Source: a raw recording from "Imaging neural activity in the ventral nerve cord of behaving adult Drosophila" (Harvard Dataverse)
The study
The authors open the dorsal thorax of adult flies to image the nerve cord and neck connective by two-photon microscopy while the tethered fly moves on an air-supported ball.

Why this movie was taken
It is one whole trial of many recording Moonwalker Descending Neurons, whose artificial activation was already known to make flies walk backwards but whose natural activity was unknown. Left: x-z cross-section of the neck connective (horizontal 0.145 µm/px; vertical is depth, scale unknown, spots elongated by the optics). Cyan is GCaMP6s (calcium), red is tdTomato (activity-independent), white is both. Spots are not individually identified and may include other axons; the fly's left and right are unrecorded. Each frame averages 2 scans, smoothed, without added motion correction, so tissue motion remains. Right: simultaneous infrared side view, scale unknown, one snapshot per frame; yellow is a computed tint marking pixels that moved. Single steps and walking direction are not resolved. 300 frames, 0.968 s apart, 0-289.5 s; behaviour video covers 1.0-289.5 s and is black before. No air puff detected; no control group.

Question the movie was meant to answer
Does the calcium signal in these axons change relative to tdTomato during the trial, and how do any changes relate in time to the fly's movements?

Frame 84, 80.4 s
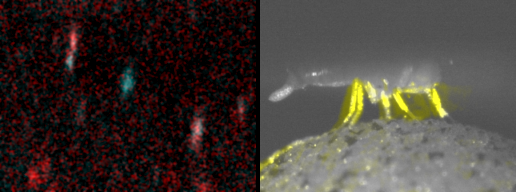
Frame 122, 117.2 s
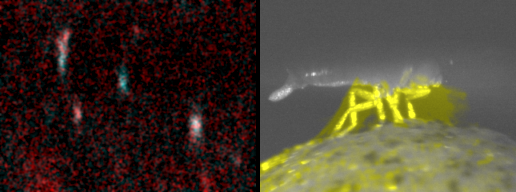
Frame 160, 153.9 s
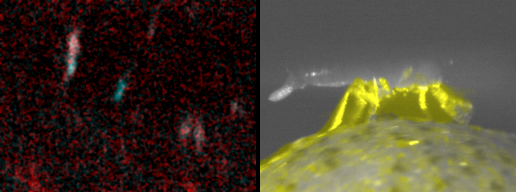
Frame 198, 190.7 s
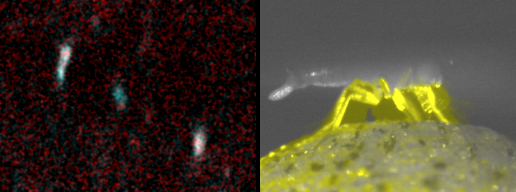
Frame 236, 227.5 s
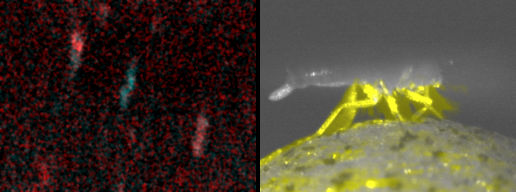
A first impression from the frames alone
Calcium stays high for nearly 7 s while the fly stands motionless. From 164.6 to about 171 s the fly stands with its legs planted, yet both axons stay GCaMP-rich. Elsewhere the same signal halved in 2-4 s, so slow sensor decay is a weak explanation. At other rests (24.2, 131.7, 221.7 s) both axons are tdTomato-dominated. Inference: there are two internal states of standing, one with continued descending firing that does not visibly move the legs, such as readiness or a gated command.

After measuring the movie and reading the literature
Backward-walking nerve fibres stay active in standing flies
In 7 of 9 stops in which no leg visibly moved (three flies, mostly two of them), nerve fibres labelled by a backward-walking line kept a calcium signal too high and too lasting to be left over from earlier activity; why is untested.

Moonwalker descending neurons make flies walk backwards when artificially activated. Can their axons stay active while a fly simply stands? Three things this movie cannot test: whether the axons are these neurons, which way the fly stepped before each stop, and whether the legs push without moving.

The observation itself holds. In frames 172-177 the fly is planted on a resting ball, yet green/red in both axons stays at 1.74-1.84 times its median for 5.8 s. Plain sensor decay with a slow 6 s half-time would have left 57% of the signal above baseline; 103% was left. Display clipping is present, but more than 300 unclipped pixels per axon are flat too. Averaging two scans per frame cannot create a plateau this long, and no frame is repeated.

Counting all four movies, 7 of 9 stances without front-leg motion were high, and all 7 outlasted a 6 s half-time. Five lasted over 4 s, in two flies. The longest, in fly 1, began as walking stopped and persisted, slowly declining, for about 30 s. Fly 2 adds one 1.6 s stop and shows no overall effect; fly 3's second trial has no suitable stance.

The proposed two states of standing are not shown. All six low still epochs in fly 3 include slight front-leg motion, and most adjoin grooming. The two low stances without it, one in fly 1 and one in fly 2, were simply falling at about the plain-decay rate. Over 23 epochs, more front-leg motion goes with lower calcium (rho -0.62). The main movie's still frames taken together do not differ from walking, and 2 of 36 equally high starts outside stillness also held up. A graded signal, high in some halts and low around grooming, fits at least as well.

The mechanism is untested. Published brake neurons can hold legs still despite artificial drive to these cells. In larvae the cells excite Pair1, whose activation in adults stops walking but spares grooming. A hidden push is possible: the ball crept in the backward-walking direction in 4 of 7 high stances, but there was no relation over all epochs, and a sensitive threshold does not exclude tiny leg movements.

The nearest paper is the source, which reports activity before backward rotation and, in what I read, nothing on standing. Sustained activity is known for backward walking. What is left as new is lasting signal during visible stillness, in two flies, without a control group and after searching open papers only.

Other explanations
1. Slow sensor decay (about 5%): 7 of 7 high quiet stances exceed a 6 s half-time, and fly 1 frames 149-157 rise. For it: some falls take 5.9 s.
2. Tissue motion, projection, averaging or clipping (about 3%): each frame averages 2 scans (about 1 s) and is smoothed, which blurs onset by about a frame but cannot make a 5-30 s plateau; no 2-photon frame is repeated (minimum frame difference 10.6-14.0); the ratio uses tdTomato, unclipped pixels are flat, and axons agree.
3. Sensor saturation (about 5%): main plateau 1.8 is below the movie maximum of about 2.4; in fly 1 five starts from a similar height outside stillness kept only 0.32-0.59 over 5 frames, though most of these belong to one burst.
4. Hidden isometric push or tiny leg movement (about 40% as a component). For: anterior ball creep in 4 of 7 high stances; sensitive-threshold tint not zero. Against: posterior creep in 2 of 7, about zero in 1 (29 s), and no relation over 23 epochs (rho -0.05, p=0.82).
5. Brief backward steps before the halt started the activity (plausible, perhaps 40% for onset): untested, direction unresolved. It would not by itself sustain the plateau.
6. Grooming lowers the signal rather than standing raising it (about 40% for the contrast within fly 3): front-leg motion against calcium rho -0.62, nominal p=0.0015, epochs pooled over 3 flies; 0 of 6 against 7 of 9. It does not explain the plateaus in fly 1.
7. Other labelled axons, for example ascending neurons sharing the VT50660-AD half-driver: cannot be excluded.

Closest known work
Nearest: PMC6197219 (source; passages opened): same line and recordings; MDN events precede backward rotation. New here: lasting signal in stances without visible leg movement.
PMC7710706 (passages opened): proposes tonic MDN activation and cites a sustained MDN calcium response during backward walking bouts; those flies walk.
PMC6097840 and PMC8298091 (passages opened): larval MDN excites Pair1, which arrests forward locomotion; adult Pair1 activation makes flies immobile while sparing grooming. A possible mechanism, no recording of adult MDN in standing flies in the passages read.
PMC11446846 (passages opened): brake neurons hold legs still despite artificial MDN drive, even in decapitated flies; not natural activity.
PMC9605690 (passages opened): a few unidentified descending neurons encode resting.
PMC13001486 (passages opened): MDN synchrony in starting backward walking; nothing on standing flies found.
PMC6135764 (abstract only): DNp09 and freezing; a different neuron.

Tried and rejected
Ball creep as a sign of backward push: no relation over 23 epochs. Ball height as a sign of pushing down: edge detection failed (scatter 8-18 px), no result. Middle spot: tdTomato too dim. Calcium threshold for resuming walking: none, resumption at both high and low ratios. All still frames against walking in main: no difference. Quiet-frame effect in fly 2: absent (p=0.38). Fly 1 circular shift (0 of 280) rests on four epochs and is only indicative. Two discrete states of standing: not shown.

